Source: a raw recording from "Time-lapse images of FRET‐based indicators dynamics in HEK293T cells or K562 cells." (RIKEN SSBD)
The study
Clustered protocadherins are cell-surface adhesion proteins involved in neuronal self-recognition. The archive tests FRET indicators of their binding between cells, comparing original with optimized linkers and matched with mismatched protocadherin pairs; this is one of several recordings with original linkers.

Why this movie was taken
It is an acceptor-photobleaching test on live human HEK293T cells. Two separately transfected populations were co-cultured and imaged 24 h later: one expresses mouse protocadherin γB2 with donor mTurquoise2 in extracellular domain EC1, the other γB2 with acceptor Venus in EC5. Both lack the intracellular domain. Top, cyan: donor (405 nm excitation). Bottom, yellow: Venus excited directly at 515 nm, not a FRET channel. Both panels show the same 27.6 x 7.2 µm field around a cell-cell contact, one confocal plane (60x). 60 frames, about 1.03 s apart, 0 to 61.0 s. Between frames 10 (9.4 s) and 11 (10.5 s), a 515 nm pulse was aimed at an undrawn 2.8 µm circle, about 80% from the left and 35% from the top of each panel. Lightly smoothed, enlarged 3x, fixed contrast, no drift or fading correction; the brightest donor pixels saturate. Donor brightening in the circle would indicate FRET there.

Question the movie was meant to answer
Does donor or acceptor signal change in the targeted spot after the pulse, and how does each compare with the rest of the contact over time?

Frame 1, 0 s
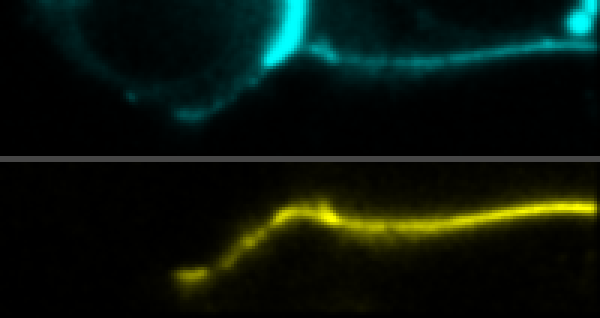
Two cell populations have built a shared adhesive contact, where γB2 protocadherins from opposite membranes probably hold each other. From structural work, matching γB2 molecules pair head-to-tail across the gap through EC1-EC4, and γB ectodomains also dimerize on the same membrane (PMC5106212). The close relative γB4, when it lacks its intracellular domain as γB2 does here, forms an ordered zigzag array between HEK293 cells (PMC11830823), so a similar lattice may trap γB2 at this junction. Pairing should bring mTurquoise2 in EC1 of one partner toward Venus in EC5 of the other. Cytoplasmic domains keep much clustered protocadherin inside cells (PMC4660814), so removing that domain should also favour the surface.

What appear to be two donor cells lie above, their dim interiors outlined by mTurquoise2. Venus forms a continuous band along their lower borders, with almost none elsewhere in the field, so the acceptor cell below has concentrated its γB2 at the contact. The very bright donor stretch between the two upper cells lacks matching Venus along most of its length, and is probably a donor-donor junction. The bright round donor body near the targeted end could be a vesicle or another membrane accumulation.

The contact is still unbleached. Overlap shows that both proteins are there, but not that they lie within FRET range. Destroying Venus locally will test this: donors that were losing energy to it should brighten. Any Venus return would report how freely γB2 exchanges.

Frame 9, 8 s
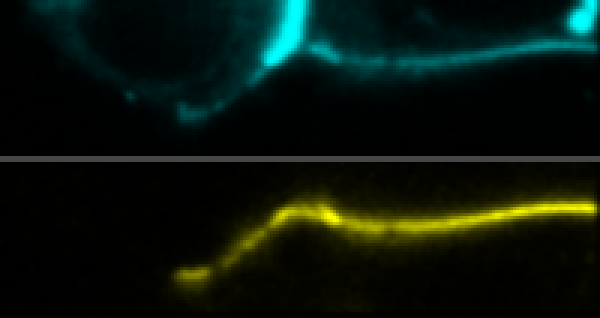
The contact holds steady through these last seconds before the pulse. mTurquoise2 and Venus keep the same course along the junction, and in the stretch about to be targeted neither changes by more than a few percent. The two membranes therefore stay apposed, and the amount of γB2 at the contact is close to constant on this timescale. The one visible event is small: a mTurquoise2 spot on the donor-cell side of the contact, beyond the targeted stretch, is present for the first 3 s and then fades. Venus has no matching spot, so it is probably a donor-cell vesicle or fold.

This steadiness does not show that γB2 is locked in a lattice: molecules could be swapping along the membrane or unbinding and rebinding, and balanced exchange of equally labelled proteins would be invisible. Only bleaching one patch can make such movement detectable.

It does provide the baseline for the test. Routine imaging costs the contact only about 2% of its Venus over these seconds, so a sharp local drop after the pulse could be assigned to the pulse. Donor in the targeted stretch scatters by about 2%, so any rise would have to exceed that to suggest FRET.

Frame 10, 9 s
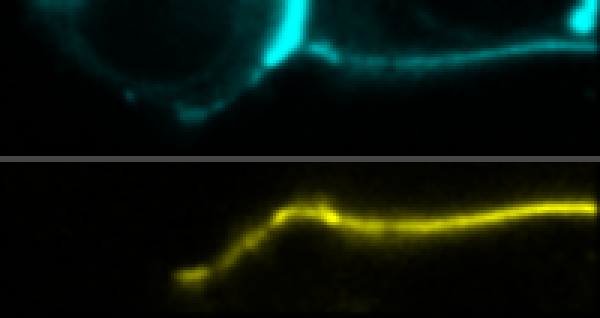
The contact does not visibly change in this last second before the pulse. mTurquoise2 and Venus still run together along the thin stretch to be targeted, and the small differences elsewhere, including where the two donor cells meet above the acceptor cell, are no larger than flicker. γB2 therefore enters the test at a near-steady level in both membranes.

mTurquoise2 is much dimmer along the Venus-lined contact than at the probable donor-donor junction. Energy loss to Venus could contribute, but the comparison cannot show it: a donor-donor junction has labelled protein in both membranes, and the cells may differ in expression or in how much γB2 they gather there. The fair comparison is the same patch of membrane before and after its acceptors are destroyed, with the unbleached contact beside it as the control.

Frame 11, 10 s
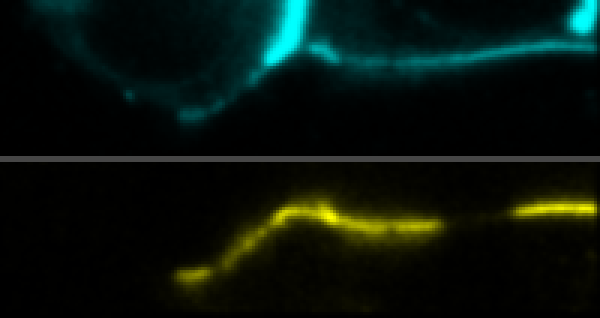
The pulse has destroyed most of the Venus fluorescence in one patch of the contact, leaving γB2 there with few working acceptors. Venus falls to about a tenth of its former level over about 3 µm, while the contact on both sides stays bright. mTurquoise2 still runs unbroken through the patch along the same course, so the donor membrane has not pulled away. The acceptor γB2 is probably still there too, with its fluorophore bleached.

In that same stretch, mTurquoise2 rises by about 15% in a single frame, some eight times its earlier scatter, while the flanking contact changes by no more than about 1%. This is what donors released from energy transfer would do, and it suggests that some EC1 donors lay within FRET range of EC5 acceptors across the gap. Two optical effects could also raise the donor signal: a cyan-emitting Venus photoproduct, and direct brightening of cyan proteins by yellow-excitation light, which reached 10-15% for CFP with no acceptor present (PMC3072413). Whether mTurquoise2 does this here is untested.

The Venus edges are sharp, so little labelled γB2 has yet moved into the patch.

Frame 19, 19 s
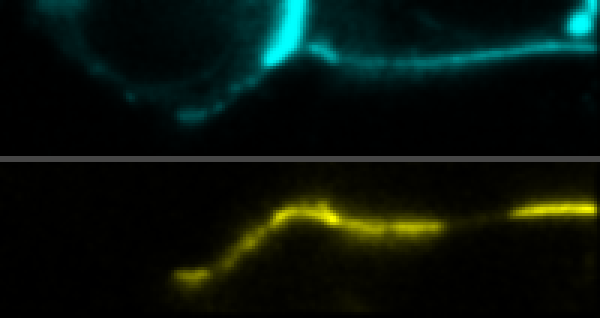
The contact is holding most of its γB2 in place: almost nine seconds after the pulse, the bleached patch is still nearly empty of Venus and its borders remain fairly sharp. Only a faint Venus thread has begun to show along the patch, from about 9% to 13% of the earlier level, so a small fraction of acceptor γB2 is probably moving in from the neighbouring membrane. A freely diffusing membrane protein would be expected to fill much of a gap this size in this time, so most molecules are probably held by pairing across the gap and by the lattice, although crowding would also slow them.

mTurquoise2 keeps its post-pulse gain in the patch, about 15-20% above its earlier level, while the flanking contact has risen only a few percent. This is expected if donors there still lack working acceptors. The persistence rules out a one-frame flicker and supports some FRET before bleaching, but a stable Venus photoproduct or lasting brightening of the donor itself could also persist.

The round donor body jitters by about 0.2 µm without settling in any direction, probably through unrelated membrane movement.

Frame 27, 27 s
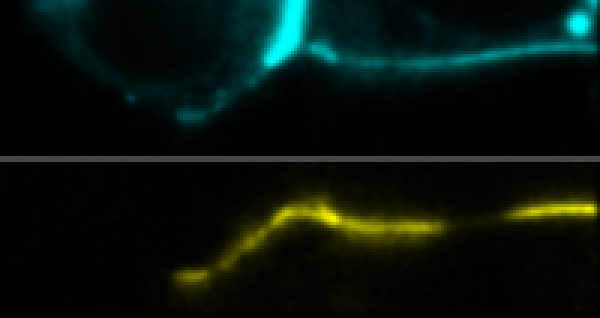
The contact is still keeping most of its acceptor γB2 where it was: about 17 seconds after the pulse, Venus remains nearly absent from the bleached patch, with only the same faint thread crossing it. Both borders of the patch have softened slightly, each Venus edge spreading from about 0.7 to 1.0 µm, as if a few labelled molecules there have mixed with bleached neighbours. That fits slow exchange at the edges, with too little movement to fill the centre. Slow unbinding from partners or from the lattice would produce this, but the movie cannot tell which bond is limiting.

mTurquoise2 remains continuous through the patch and stays about 16% above its pre-pulse level, with no clear further rise or fall. With so few working acceptors returning, little renewed quenching of the donors would be expected, so this stability is compatible with FRET before the pulse but adds no independent proof of it.

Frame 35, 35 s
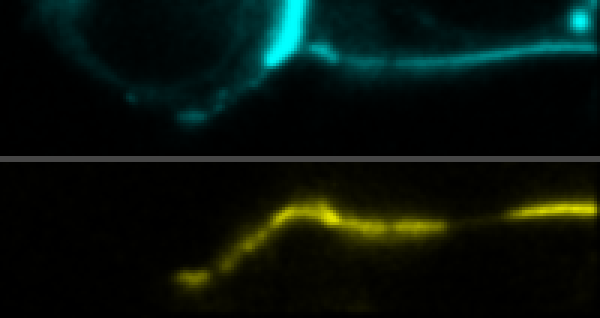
The contact still holds its γB2 nearly in place. About 25 seconds after the pulse, the bleached patch remains mostly empty of Venus, with only the faint thread and two slowly softening borders. Since unbleached neighbours have had more time to enter without filling it, most acceptor molecules here are probably immobile or exchange much more slowly than this. mTurquoise2 stays continuous through the patch and keeps its gain of about 16%.

A narrow notch, about half a micrometre wide, lies about 2 µm from the patch toward the donor-donor junction. It has been there since the start, so the pulse did not cause it. mTurquoise2 dips there by about a third and Venus by about a quarter. γB2 in the two membranes is therefore thinned together, unlike in the bleached patch, where only Venus was lost. The lattice may be sparser locally, or a small membrane fold or vesicle may push part of the contact out of the focal plane; one plane cannot tell. Joint thinning fits coupled partners but does not prove binding.

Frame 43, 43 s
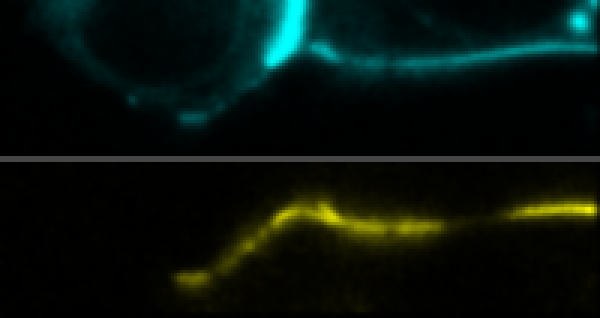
The contact keeps its γB2 largely pinned: about 33 seconds after the pulse, the bleached patch still has only a faint Venus thread. Its borders have not advanced into the gap, though they have softened to about 1.1-1.4 µm, so neighbours mix only slowly. Because this γB2 lacks its intracellular domain, anchoring to the cytoskeleton through that domain cannot explain the retention. Extracellular pairing and lattice contacts are the more likely hold. Supply may also limit recovery, since the acceptor cell shows almost no Venus outside the contact, and the beam probably bleached the contact above and below this plane too. The unbleached contact has lost about 15% of its Venus to routine imaging, which also hides a little of any return.

mTurquoise2 stays continuous through the patch, still about 13-16% above its pre-pulse level, so donors there show no convincing renewed quenching.

The narrow notch beside the patch persists in both mTurquoise2 and Venus without clearly widening or closing. γB2 therefore remains thinned together there, as a stable local defect or fold rather than a spreading detachment.

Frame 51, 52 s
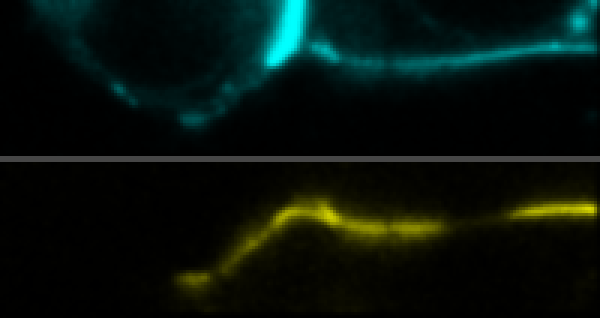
The contact is still holding its γB2 in place: about 42 seconds after the pulse, the bleached patch has regained little more than the faint Venus thread, while its borders keep softening slowly. mTurquoise2 there remains about 13-16% above its pre-pulse level, so the donors still give no convincing sign of renewed quenching.

The donor cells are more active than their contact. From about 46 s, a small mTurquoise2 spot sits on the donor-cell side of the unbleached contact, just under 2 µm beyond the patch, and it remains there. Venus shows no matching spot, so this is probably a donor-cell vesicle or membrane fold reaching the junction, much like the one seen there in the first 3 s. Its position outside the bleached patch argues against unquenching caused by the pulse. In the other donor cell, a bright punctum appears on the free lower border at about 51 s beside a dimmer one, and a second begins to brighten just inside the Venus-lined contact. The round donor body has been dimming for some time, perhaps by moving out of focus.

The narrow notch persists without widening, so the contact shows no spreading detachment.

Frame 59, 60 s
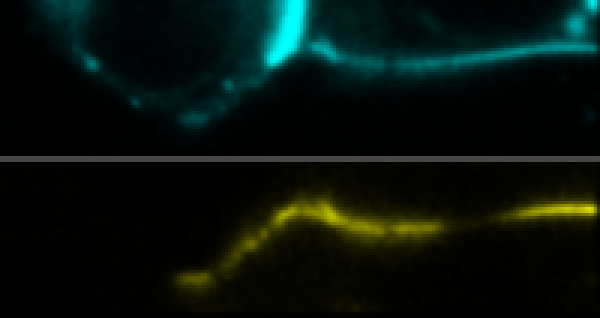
A donor cell is moving γB2-containing cargo while its contact stays nearly static. In the donor cell on the far side of the donor-donor junction, a bright mTurquoise2 punctum on the free lower border holds still until about 56 s, then travels some 1.6 µm along the border, away from the contact, by 60 s. Its smaller companion stays behind. This stop-and-go run of roughly 0.4 µm/s is plausible for motor-driven vesicle transport and makes a surface cluster less likely, though the movie shows no motor or track. A second punctum, just inside the same cell's contact, flares at 53-54 s, fades, and brightens again from about 58 s without travelling far; it may be moving in and out of focus. The spot beside the unbleached contact is no longer distinct, so that accumulation was transient.

About 50 seconds after the pulse, Venus is still largely missing from the patch. Both borders have softened to about 1.3-1.5 µm, consistent with slow exchange. mTurquoise2 stays about 14-17% above its pre-pulse level, and the narrow joint notch persists. The contact thus shows clear, lasting acceptor loss, matched by a clear, lasting donor gain that fits FRET.

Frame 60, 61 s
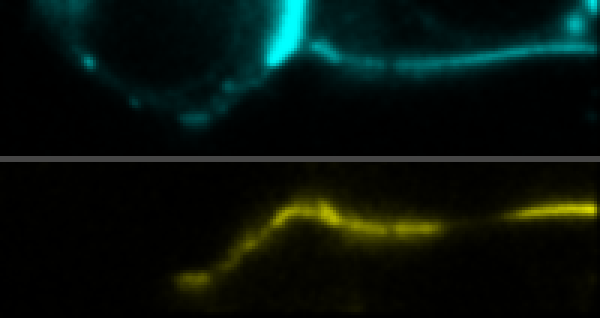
The contact ends the recording with its γB2 still largely held in place: about 51 seconds after the pulse, Venus has not refilled the patch, while the flanking contact stays bright, about a quarter dimmer from routine imaging and more so within a micrometre of the patch. The exact reach of each border shifts from frame to frame, but both are about twice as gradual as just after the pulse. That is the mark of slow exchange between labelled and bleached neighbours. mTurquoise2 still runs through the patch at about 14-17% above its pre-pulse level. The narrow notch remains in both proteins, so γB2 in the paired membranes is still thinned together there.

The travelling donor punctum has shifted only about 0.2 µm further along the free border, so its run is probably slowing or pausing.

The pulse therefore caused a local, lasting acceptor loss and a local, lasting donor rise. The rise is what FRET between paired γB2 predicts, but a Venus photoproduct or direct brightening of the donor is not excluded, and the slow recovery shows retention without identifying which bond provides it.

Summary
Two donor cells and an acceptor cell share a contact where γB2 from opposite membranes accumulates. From structural work, γB2 pairs head-to-tail through EC1–EC4 (PMC5106212), and the related γB4, without its intracellular domain, forms an ordered array between HEK293 cells (PMC11830823). Venus lies almost only along the donor cells' borders, fitting capture of acceptor γB2 by its partners.

The contact was steady until 9.4 s. By 10.5 s the pulse had removed about 90% of Venus fluorescence from about 3 µm of contact, while mTurquoise2 there rose about 15%. Through 61 s only a faint Venus thread appeared and both borders softened, so most acceptor γB2 exchanged slowly. Pairing and lattice contacts probably hold it, since the intracellular domain is absent; crowding, sparse supply and bleaching above and below this plane could also limit recovery. The contact stayed joined around the patch, while one donor cell moved a bright γB2 punctum along its free border between about 56 and 61 s.

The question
Yes, both signals change, in opposite directions. Venus in the patch fell to about 9% between 9.4 and 10.5 s and stayed at 11–14%, while the distant contact faded steadily to about 75–80% by the end. mTurquoise2 in the patch rose about 15% in one frame, against a pre-pulse scatter under 2%, and remained 11–20% above baseline to the end. The flanking contact changed by at most about 1% at the pulse and a few percent afterwards. This is the pattern expected of FRET, with an apparent efficiency near 13–15% if all of the rise is unquenching. A Venus photoproduct or direct brightening of the donor, 10–15% for CFP in other work (PMC3072413), could contribute. Two other original-linker recordings rose about 8% and 20%; an optimized-linker recording of the same fluorescent proteins rose about 50% at similar bleach depth. That argues that real FRET can far exceed these artefacts, but does not apportion this smaller rise. Donor-only bleaching and a mismatched pair are needed.

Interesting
1. Both patch borders soften slowly, from about 0.7 to 1.3–1.5 µm, while the centre hardly recovers. Read as simple diffusion, this is roughly 0.005 µm²/s, very slow for a membrane protein. Confidence in the softening is fairly high, in the mechanism low. Bleaching pairing-deficient and same-membrane-contact mutants would test which bond sets the rate.

2. A narrow notch, about 2 µm from the patch toward the donor-donor junction, thins both proteins by roughly a quarter to a third. It is present from 0 s to the end at the same place, perhaps deepening slightly, so the pulse did not make it. It could be a lattice gap or a membrane fold. Confidence that it exists is high. A membrane dye with z-stacks or electron microscopy would distinguish these.

3. The donor punctum paused for about 5 s, then ran about 1.6 µm at roughly 0.4 µm/s. Motor-driven vesicle transport is plausible, with moderate confidence. Depolymerizing microtubules and quenching surface fluorescence would test for transport and for an internal location.

